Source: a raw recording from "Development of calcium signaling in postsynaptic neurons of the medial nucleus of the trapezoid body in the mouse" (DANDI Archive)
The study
The authors image calcium in neurons of the medial nucleus of the trapezoid body (MNTB), an auditory brainstem relay in which each neuron is driven by a giant glutamatergic synapse, the calyx of Held. Slices come from mice aged one day to three weeks, spanning hearing onset at about day 12, and receive transmitter receptor agonists or trains of electrical stimuli.

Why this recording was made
It is one of many in the collection, here a slice from a postnatal day 7 mouse (sex not recorded) given electrical trains. The attached analysis lists 10, 50 and 100 Hz, but stimulus times are not stored. Widefield fluorescence of GCaMP, brighter when calcium rises. Left: fluorescence at fixed contrast, not corrected for bleaching. Right: dF/F against each pixel's running 40 s median after removing a linear trend, from -5.5% (black) to +16.5% (white), dark grey meaning no change; slow or sustained changes are suppressed. Paired light and dark edges there suggest tissue movement, which was not corrected; bands or uniform shifts may be optical. Each frame averages two raw frames, about 2 s per frame, from 0 to 296.2 s, so fast events are blurred. Pixels are binned 2x2; scale not recorded.

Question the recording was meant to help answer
Does calcium in MNTB neurons change during electrical stimulation at this age, and if so in which cells, when and by how much?

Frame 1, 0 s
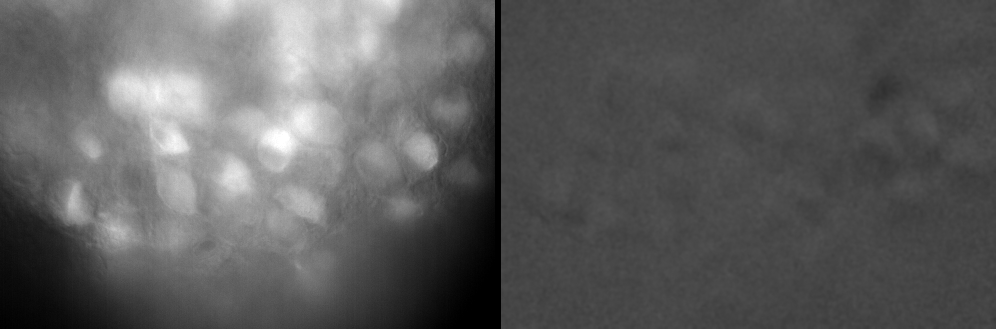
The principal neurons of the MNTB show no sign of synchronous activity as the recording opens. About twenty rounded to oval GCaMP-expressing cell bodies are packed together, as expected for this nucleus, with blurred glow from others out of focus. In the mature nucleus each neuron normally receives one calyx of Held, a glutamatergic terminal wrapped around its soma, which relays spikes from the cochlear nucleus and drives glycinergic inhibition of other auditory brainstem nuclei.

At postnatal day 7, before hearing onset, the calyx is still maturing. In other work, synaptic activity lets calcium into these neurons through NMDA receptors, which decline after hearing onset, and calcium-permeable AMPA receptors, and much more enters through voltage-gated channels opened by spikes (PMC7689866). Metabotropic receptors might also release stores. The trains test whether presynaptic firing at different rates loads these somata with calcium, and which ones.

The dF/F map is almost uniform, and the close-up shows no cell standing out. One patch among the neurons at one side of the group is slightly below its local baseline, which could reflect calcium about to rise there or slight tissue movement. Brighter somata in the raw image may simply express more GCaMP or lie in better focus, so brightness alone does not show higher calcium.

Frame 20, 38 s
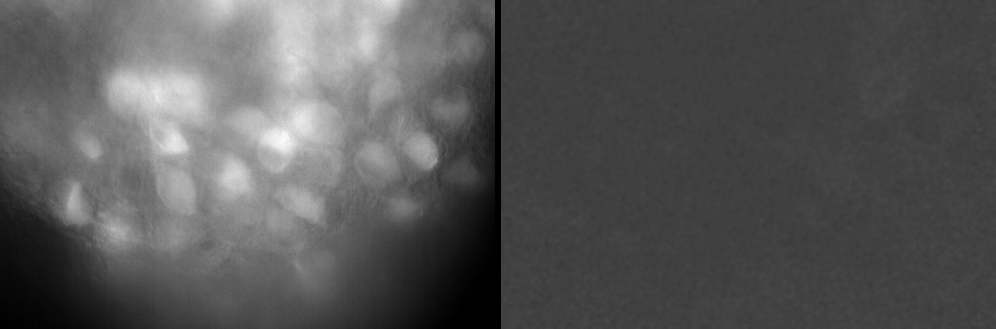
Most principal neurons show no fast, large transient like one expected from a strong train; they only dim by 2 to 3% along with the tissue around them, as bleaching would do. That does not show that no stimulus arrived: brief, small calcium rises would be blurred here, and stimulus times are unknown.

The exception is slow. The patch that opened below its baseline overlies a soma that was barely distinguishable at first and is now plain in the raw image. Its excess over its surroundings climbs steadily through all 38 s, by about 5% of its brightness. A paler neighbour below it gains about 2%. The map goes almost flat because its running baseline absorbs this slow change, so the early fading of the deficit does not time the rise.

The whole soma fills in while cells beside it do not, and no dark ring forms around it as refocused light would leave; the tissue barely moves. A slow calcium rise in single neurons is therefore the better reading, perhaps from depolarization or impaired calcium clearance. Its tens-of-seconds pace and confinement to one side argue against a synchronous calyceal response.

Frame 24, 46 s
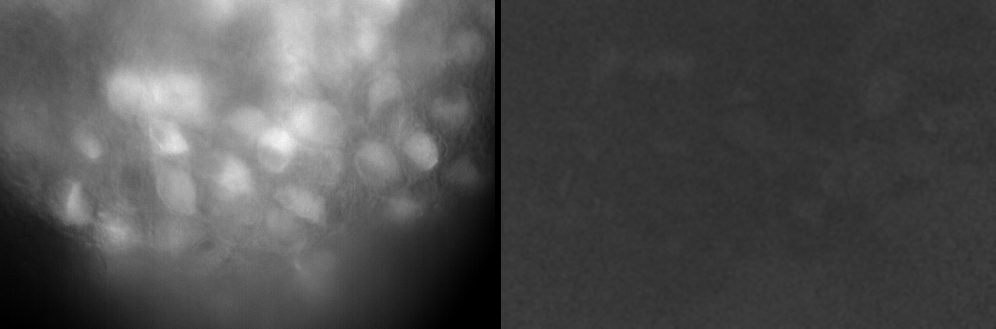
The principal neurons still show no fast calcium transient. The lateral soma that brightened slowly is still gaining on its surroundings, as is its paler neighbour, and a soma near the middle of the group is beginning to do so. These gains emerge over several seconds and stay near 1% or less. The tissue holds its position, so a slow calcium rise in a few neurons remains the likelier cause, although a small change in depth cannot be excluded.

At 46 s the whole map drops by roughly one percent within about 2 s, including the cell-poor tissue below the neurons. Because cells and background fall together, this is more likely an illumination or focus shift than calcium being cleared from every neuron at once. The somata that look relatively lighter against it stand out partly because their own baseline is climbing. A train that drove many calyces strongly should have lifted cell bodies above the background, and none stands out that way yet, although small, brief responses could be missed.

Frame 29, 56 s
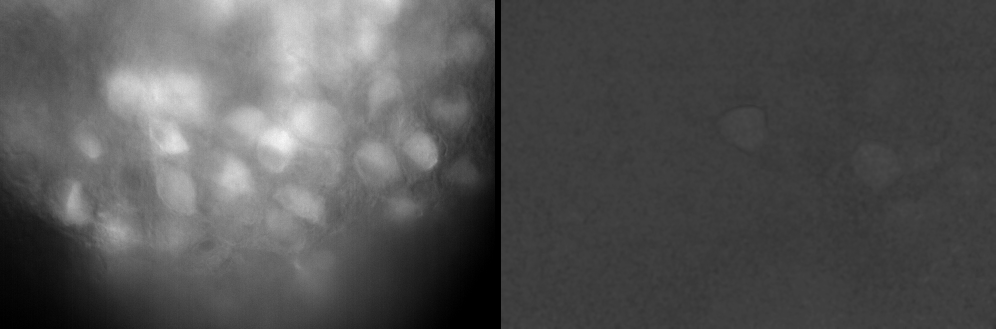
Two principal neurons now probably carry a raised calcium level that is still climbing, while most of their neighbours stay put. One lies near the middle of the group and the other toward its side, separated by somata that do not change. Between 46 and 56 s the central neuron gains nearly 2% in raw fluorescence beyond its surroundings, filling the soma. The second, already rising from the start, gains a further 1%, while the cell above it that brightened first levels off.

The dF/F map shows these rises as only about 1%, because each cell's baseline climbs with it. Filling of whole somata without movement or a widening dark ring favours calcium over drift. The slow climb without a sharp onset resembles gradual calcium entry or weak clearance more than a strong calyceal train, though low-rate firing cannot be excluded.

The field-wide dip fades from the map, but the raw signal stays about 1% down in cells and tissue alike, so it is the baseline that is adjusting.

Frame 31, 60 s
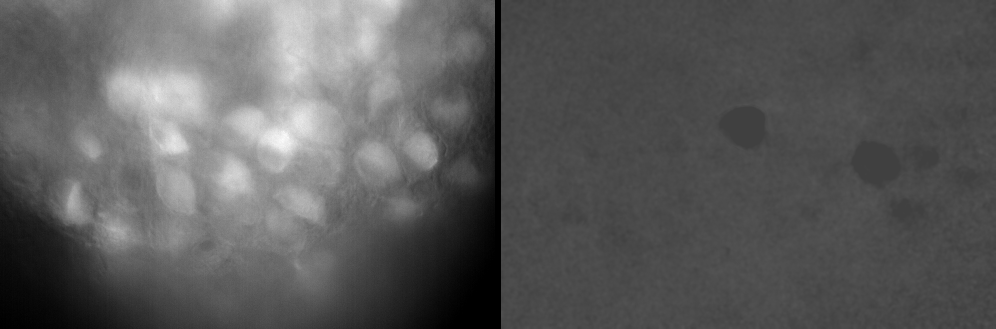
The central neuron's calcium is probably rising faster, although the dF/F map makes it look dark against its neighbours. In the raw fluorescence it brightens by about 2.5% between 56 and 60 s, against roughly 1% around it, and the lateral neuron also keeps gaining. The two somata sit exactly at "no change", with smooth, grain-free interiors, because a cell that climbs steadily sets its own running baseline. A few smaller patches beside the lateral neuron partly do the same. The map therefore hides the largest single-cell changes in the field.

Around them, cells and cell-poor tissue dip by about 1% at 58 s, an optical-looking flicker, and then jump to about 1% above baseline by 60 s. The jump is quick and broad and strongest under the middle of the group rather than at individual somata. Diffuse calcium entry in out-of-focus cells and neuropil after a weak train could do this, as could an optical shift. No neuron yet shows a clear train-like transient that rises and decays on its own.

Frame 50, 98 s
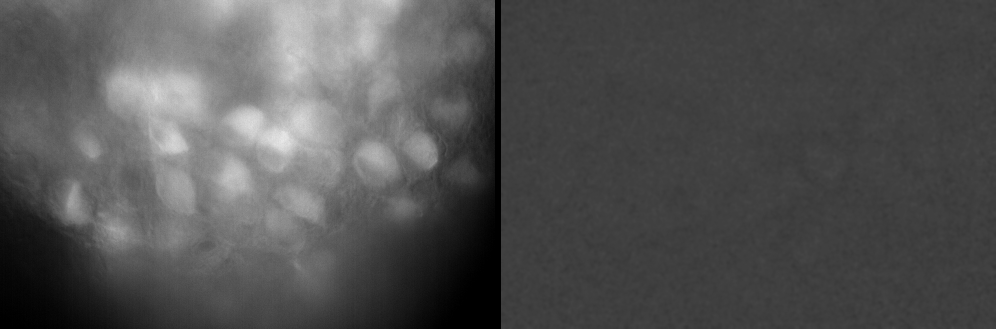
The central and lateral neurons have kept gaining calcium slowly, on different schedules, while most of the nucleus only dims. The central soma climbs fastest between 60 and 70 s, peaks about 4% above its 60 s excess near 84 s, then starts to slip. The lateral one is still creeping up at 98 s. The soma above it, first to brighten, has been losing its excess since about 60 s, and a large pale soma between the two is starting to gain. Their neighbours dim by several percent from the opening, as bleaching would do. The dF/F map misses all this because its baseline follows each cell.

A rise that visits single somata at different times is hard to explain by focus drift. It could reflect sustained depolarization or failing extrusion in neurons stressed by slicing; in neonatal cortical slices, injured calcium-loaded neurons are commonest near the cut surface (PMC11232372).

The field-wide elevation peaks at 62 to 64 s and is gone by about 72 s, in cells and cell-poor tissue alike. Its quick rise and decay over about 10 s would suit diffuse calcium after a weak train as well as an optical shift. No single neuron follows that course.

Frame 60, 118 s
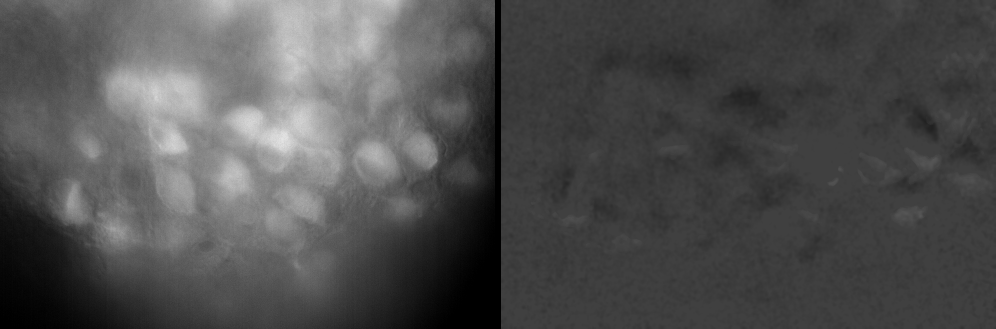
Two more principal neurons are gaining calcium slowly, and none shows a train-like response. The large pale soma between the central and lateral cells brightens steadily relative to its surroundings from 98 to 118 s, by about 2% of its fluorescence. A soma near the cell-poor margin follows with nearly 1%. The central neuron meanwhile declines slightly and the lateral one holds its plateau. The central patch that stays featureless at "no change" is the pale soma, as expected of a cell climbing steadily enough to set its own baseline. This staggered order, cell after cell, supports single-neuron calcium over refocusing.

From about 104 s, deficits of up to roughly 2% grow along the same side of several somata, the side away from the cell-poor tissue, with pale crescents opposite. Calcium entering or leaving a neuron should change its whole soma, so these paired edges are not calcium clearance. The cells themselves hardly move, so the edges probably come from the running baseline, which may draw on later frames, rather than from real creep. A brief field-wide dimming near 114 s again looks optical. Small calcium responses could be hidden beneath these patterns.

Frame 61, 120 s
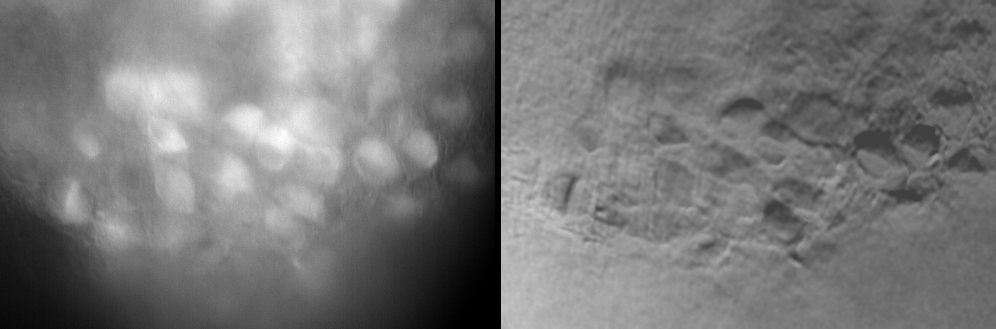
The nucleus brightens abruptly, and most of the added light does not come from the somata in focus. Within about 2 s the raw fluorescence climbs by roughly 7% over the field, least in the lateral cells. Bright somata and the dimmer tissue between them gain about the same amount of light, so the dimmer places rise more in dF/F. A stronger lamp would have lifted the brightest cells most, so a simple change in illumination fits poorly. Calcium entering deeper, out-of-focus neurons and neuropil fits better, because scattered fluorescence from below spreads widely in widefield images (PMC7647397) and can light the cell-poor tissue too. The sharp onset would suit a train; added background light cannot be excluded.

Two somata rise further than their surroundings: the large pale soma by nearly 2% and the one near the cell-poor margin by about 1%. Both were already gaining, and either a train or the movement could add to that.

The cells have also begun to shift, by a few percent of a soma diameter, away from the cell-poor margin. The dark caps and pale edges mark this displacement and cannot be read as calcium clearance.

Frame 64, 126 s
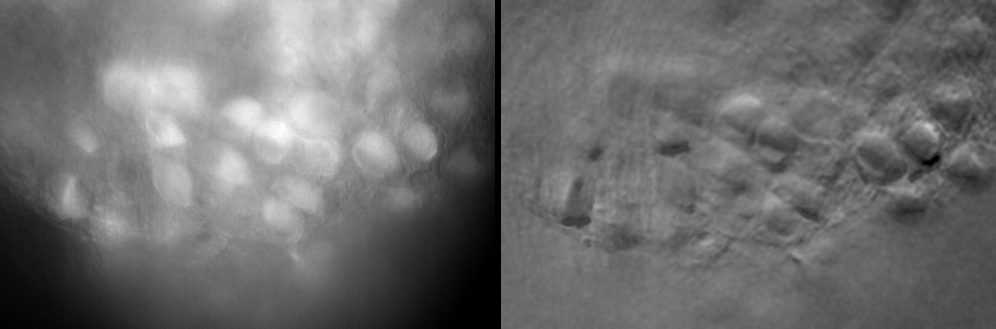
The shared signal peaks and begins to fall, while one principal neuron keeps an increase of its own. Fluorescence reaches almost 9% above its earlier level at 122 s and is still nearly 7% up at 126 s, in cell-poor tissue, neuropil and most cells together. A decay over seconds suits calcium being extruded from neuropil and out-of-focus cells, although fading background light could follow the same course.

The soma near the cell-poor margin departs from this. Between 120 and 124 s it gains a further 2 to 3% over its surroundings and holds it at 126 s, now a filled, distinct cell. The large pale soma also stays raised. These are the best candidates for a train-linked somatic rise, but both were already climbing slowly, neither has recovered, and a change of depth during the movement could contribute.

The whole group slides away from the cell-poor margin between 120 and 124 s, by up to about a third of a soma diameter, and has just begun to ease back. Pale caps face away from the margin and dark edges face it, so the strongest lateral and upper-central signals report displacement rather than calcium. A small response within these somata could still be masked.

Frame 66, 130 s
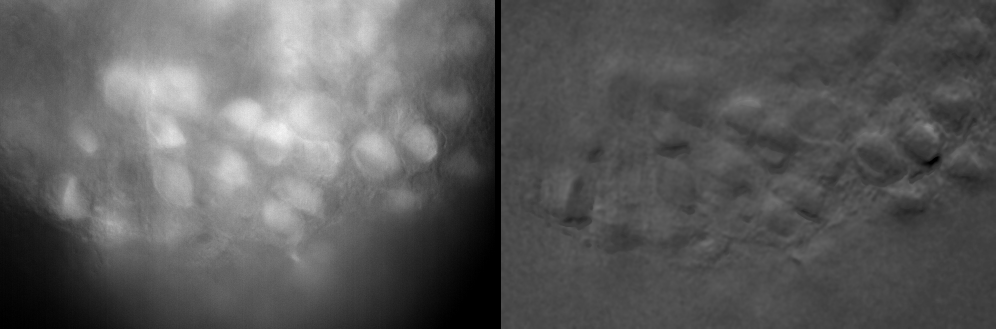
The nucleus keeps losing the shared signal but has not returned to its earlier level: raw fluorescence is still about 4% up at 130 s, down from nearly 7% at 126 s. The dF/F map shows only roughly 1% because its baseline already includes part of the event. Somata, neuropil and cell-poor tissue fall by similar amounts, so slow extrusion from diffuse GCaMP-expressing processes and fading background light both remain possible.

Most neurons stand no higher above their surroundings than before. The exceptions are the soma near the cell-poor margin and the large pale one, which hold the excess they gained, so in them calcium is probably not yet being cleared.

The slice moves much less now and eases slightly back toward the cell-poor margin; pale and dark edges keep their orientation around the somata. The cells remain displaced from where the running baseline was set. Most dark patches fade into their surroundings as the general elevation subsides, so they are not separate calcium recoveries; the deep lateral edge persists as a displacement mark.

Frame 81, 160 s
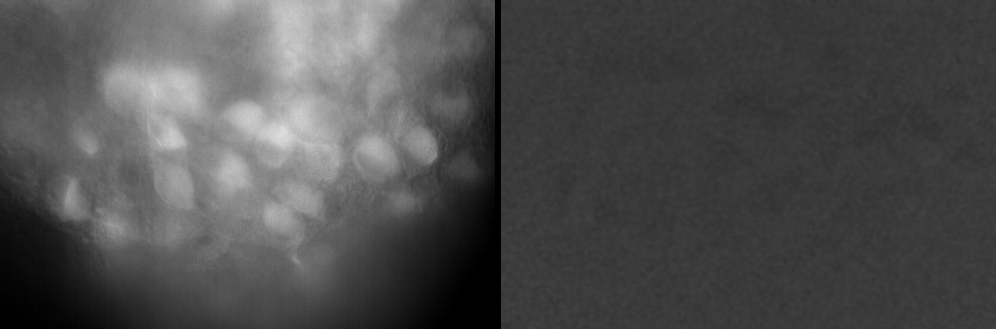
The nucleus loses the rest of the shared signal gained at 120 s, returning to its earlier raw level at about 160 s. Half was gone within about 7 s of the peak; the slow tail could be calcium clearance in neuropil and out-of-focus cells, with bleaching adding to the fall. The map goes flat and almost grain-free at 140 s, as it would if most pixels were falling steadily and setting their own baseline.

One principal neuron does not follow. The soma near the cell-poor margin, faint before 120 s, keeps its excess over its surroundings, close to 4% of its brightness, throughout this time. The large pale soma and the central and lateral cells slowly lose theirs. A single neuron left bright while the field recovers suggests a sustained calcium load there, although a depth change at 120 s could also have brought it into view.

The displacement edges vanish by 144 s, partly because the baseline adopts the new positions and partly because the slice has crept back about half of the way it moved. The faint field-wide dip at 160 s, well under 1%, is not evidence of calcium clearance.

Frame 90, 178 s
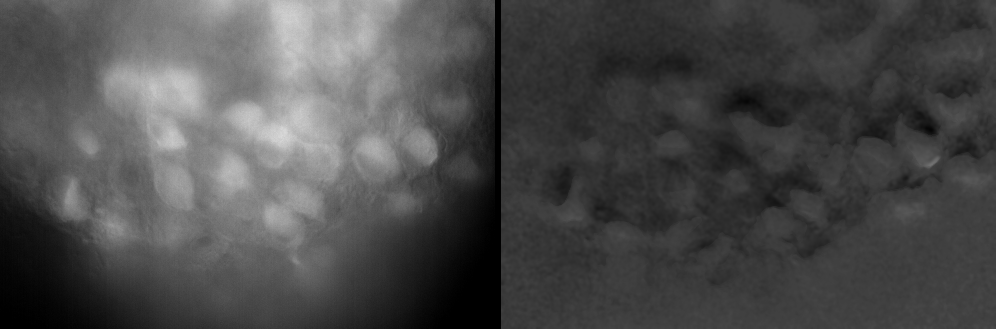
The principal neurons still show no train-like calcium response; what returns in the map is the displacement pattern seen before 120 s. From 164 to 178 s, deficits deepen steadily to roughly 2 to 4% along the side of several somata facing away from the cell-poor margin, while a lateral soma gains a bright opposite edge. Many soma interiors sit near "no change", and the cell-poor tissue stays flat, so this is neither whole-cell calcium loss nor a general dimming. Fading calcium in the neuropil could add to the dark gaps between cells.

The somata barely move in the raw image while these deficits grow, easing only slightly toward the cell-poor margin. If the running median is centred, it draws on later frames too, and an approaching displacement would lower dF/F before the tissue moved. The present buildup probably arises this way, so I would not assign it to neuronal calcium.

The soma near the margin holds its raised fluorescence, and one of a blurred bright pair on the opposite side of the group is slowly gaining on its partner, perhaps the next cell to load calcium.

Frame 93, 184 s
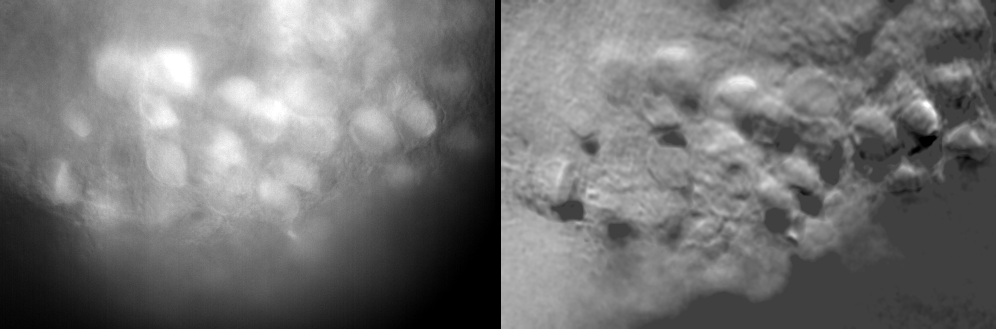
The nucleus brightens abruptly again at 180 s, and the timing now suggests stimulation. This jump comes 60 s after the one at 120 s, and the small, quick rise at 60 s fits the same spacing; the three grow from about 1% to 9% to 12% over the field, as trains of rising frequency might. Separate sweeps joined together, with partial recovery from bleaching between them, would not readily explain that growth.

Cell bodies and neuropil again rise together, by 5 to 8% in the lateral cells and up to about 16% between cells elsewhere, so most of the light probably comes from out-of-focus cells and processes. One neuron of the blurred bright pair rises visibly more than its partner and stays brighter at 184 s. The pale upper sides on other somata track displacement: the cells blur at 180 s and are carried away from the cell-poor margin through 184 s, by most of a soma diameter, leaving flat "no change" patches where they had been. A bright arc crossing the cell-poor edge only at 182 s suggests a bath or electrode disturbance. Diffuse calcium is favoured, but movement prevents measuring it in most individual neurons.

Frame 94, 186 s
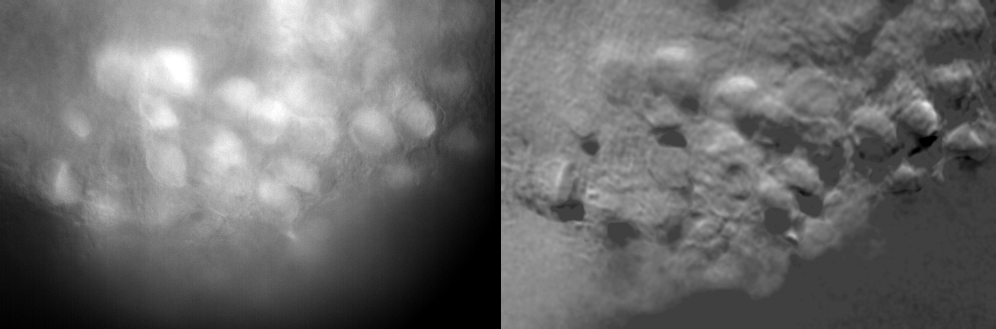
The nucleus begins to lose the signal it gained at 180 s, and its principal neurons still show no decay distinct from their surroundings. From 184 to 186 s, dF/F falls by roughly 1 to 2% in somata, neuropil and the brightened cell-poor tissue alike. The early fall after 120 s was similarly shared and gradual, so the two events probably have the same cause. Slow calcium clearance from diffuse GCaMP-expressing processes and out-of-focus cells could produce this, as could fading background light or renewed bleaching.

The slice has nearly stopped moving: pale and dark edges stay in place around the somata, including the strongest lateral pair. The flat patches beside several cells barely change, and one starts to dip below baseline along its upper edge. They probably mark ground the somata vacated, where each pixel sets its own baseline, rather than unresponsive neurons. Calyx-driven calcium in individual somata therefore remains unresolved.

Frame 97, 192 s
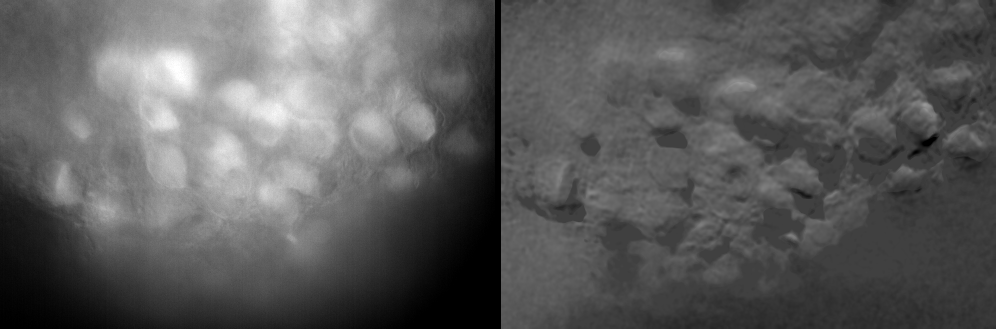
The nucleus keeps losing the signal it gained at 180 s, while one principal neuron holds an excess of its own. From 186 to 192 s, raw fluorescence falls from about 7% to under 5% above its earlier level, in neuropil, in most somata and in the brightened part of the cell-poor tissue; the dF/F map falls by nearly as much. The pale caps on the upper and upper-central somata fall with the tissue around them, so they remain displacement marks on top of a shared decay rather than calcium-loaded cells.

The brighter neuron of the blurred pair behaves differently: it fades more slowly than its partner and its surroundings, so its excess persists. Calcium retained in that cell would do this, as would a change in its depth.

The shared course resembles the fall after 120 s, supporting a common cause. Slow extrusion from neuropil and out-of-focus cells could produce it, but so could fading background light or bleaching.

The slice is now easing back toward the cell-poor margin by nearly a tenth of a soma diameter. The edges keep their orientation, and flat patches spread along that margin, probably as more pixels set their own baseline.

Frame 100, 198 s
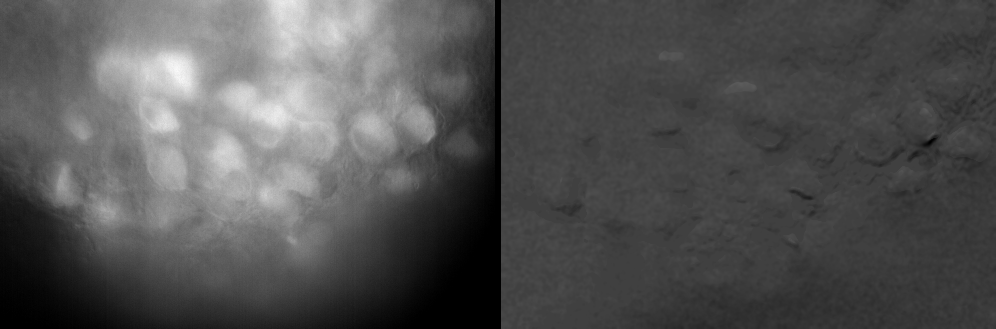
The MNTB has not returned to its pre-180 s state, even though dF/F in somata and neuropil falls to within about 0.5% of "no change" by 198 s. Raw fluorescence falls too, by about 2% since 192 s, but is still between 2 and 3% above its earlier level, so the map flattens a little ahead of the tissue. The shared signal has lost about half of its peak within 8 to 10 s, much like the fall after 120 s. Slow extrusion from diffuse processes and out-of-focus cells fits this, but so does fading background light. About 1% of the drop comes between 196 and 198 s, almost everywhere at once, and that step is more likely optical.

One soma does stay raised as a whole cell: the brighter of the blurred pair keeps an excess over its surroundings that it did not have before 180 s. The soma near the cell-poor margin also remains brighter than it was before 120 s. The thin pale caps on two upper neurons and the dark lateral and central edges persist as displacement marks while the slice keeps easing back.

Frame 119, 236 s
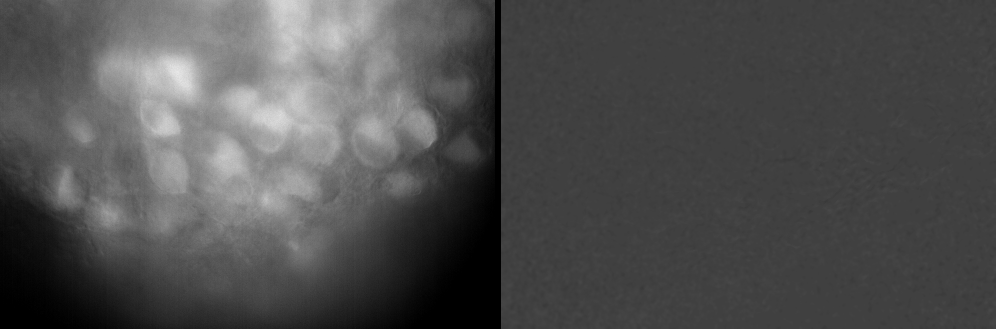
The nucleus loses the rest of the shared signal gained at 180 s, reaching its earlier raw level by about 222 s, and no soma rises and decays on its own with it. Somata and the surrounding haze dim together through 236 s. Slow calcium clearance in diffuse processes would do this, with bleaching or fading background light adding to it.

Single neurons still differ. The brighter cell of the blurred pair keeps its excess, while the lateral, pale and margin somata that loaded earlier slowly lose theirs, the lateral one dimming most at its centre. A small far-lateral soma stands out increasingly from its surroundings, which could be another slow calcium gain or the cell returning to focus as the slice moves.

The displacement edges fade to traces by 210 s and are gone by 216 s. The slice creeps back toward the cell-poor margin by more than a tenth of a soma diameter over these 38 s, and the baseline follows it. The map then becomes nearly featureless, as steady dimming would make it, so this flatness does not prove constant calcium.

The deficits that built up before 120 and 180 s are absent here. If the median is centred and the 60 s spacing holds, any event near 240 s should involve little lasting displacement or brightening.

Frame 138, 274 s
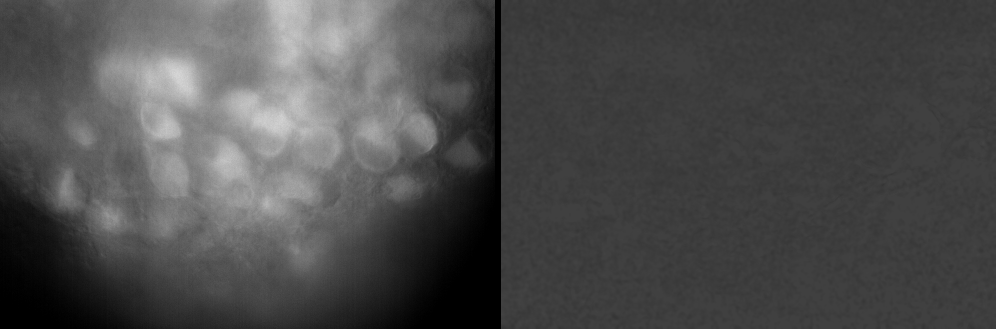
The principal neurons remain quiet, and no event like those at 120 and 180 s appears around 240 s. At 242 s the map is flat and the somata keep their brightness, although a small response under about 2 s could have been missed. With the small rise at 60 s, this fits three train-linked events, one per listed frequency, and weakens the alternative of joined 60 s sweeps, which should have produced another jump. Without stimulus times it proves neither.

Somata and the surrounding haze dim slightly together through 274 s, more like bleaching or fading background light than calcium clearance by particular cells. The flat map would hide such a slow decline, along with any sustained calcium change. One small far-lateral soma goes against it, gaining about 1% over its surroundings.

The whole group creeps back toward the cell-poor margin, by about a tenth of a soma diameter on each side, still recovering from the shift at 180 s. The far-lateral cell gains a clearer rim as it moves, so refocusing could explain its gain as well as calcium. The dip of under 1% at 274 s spans cells and cell-poor tissue alike, so it is probably optical.

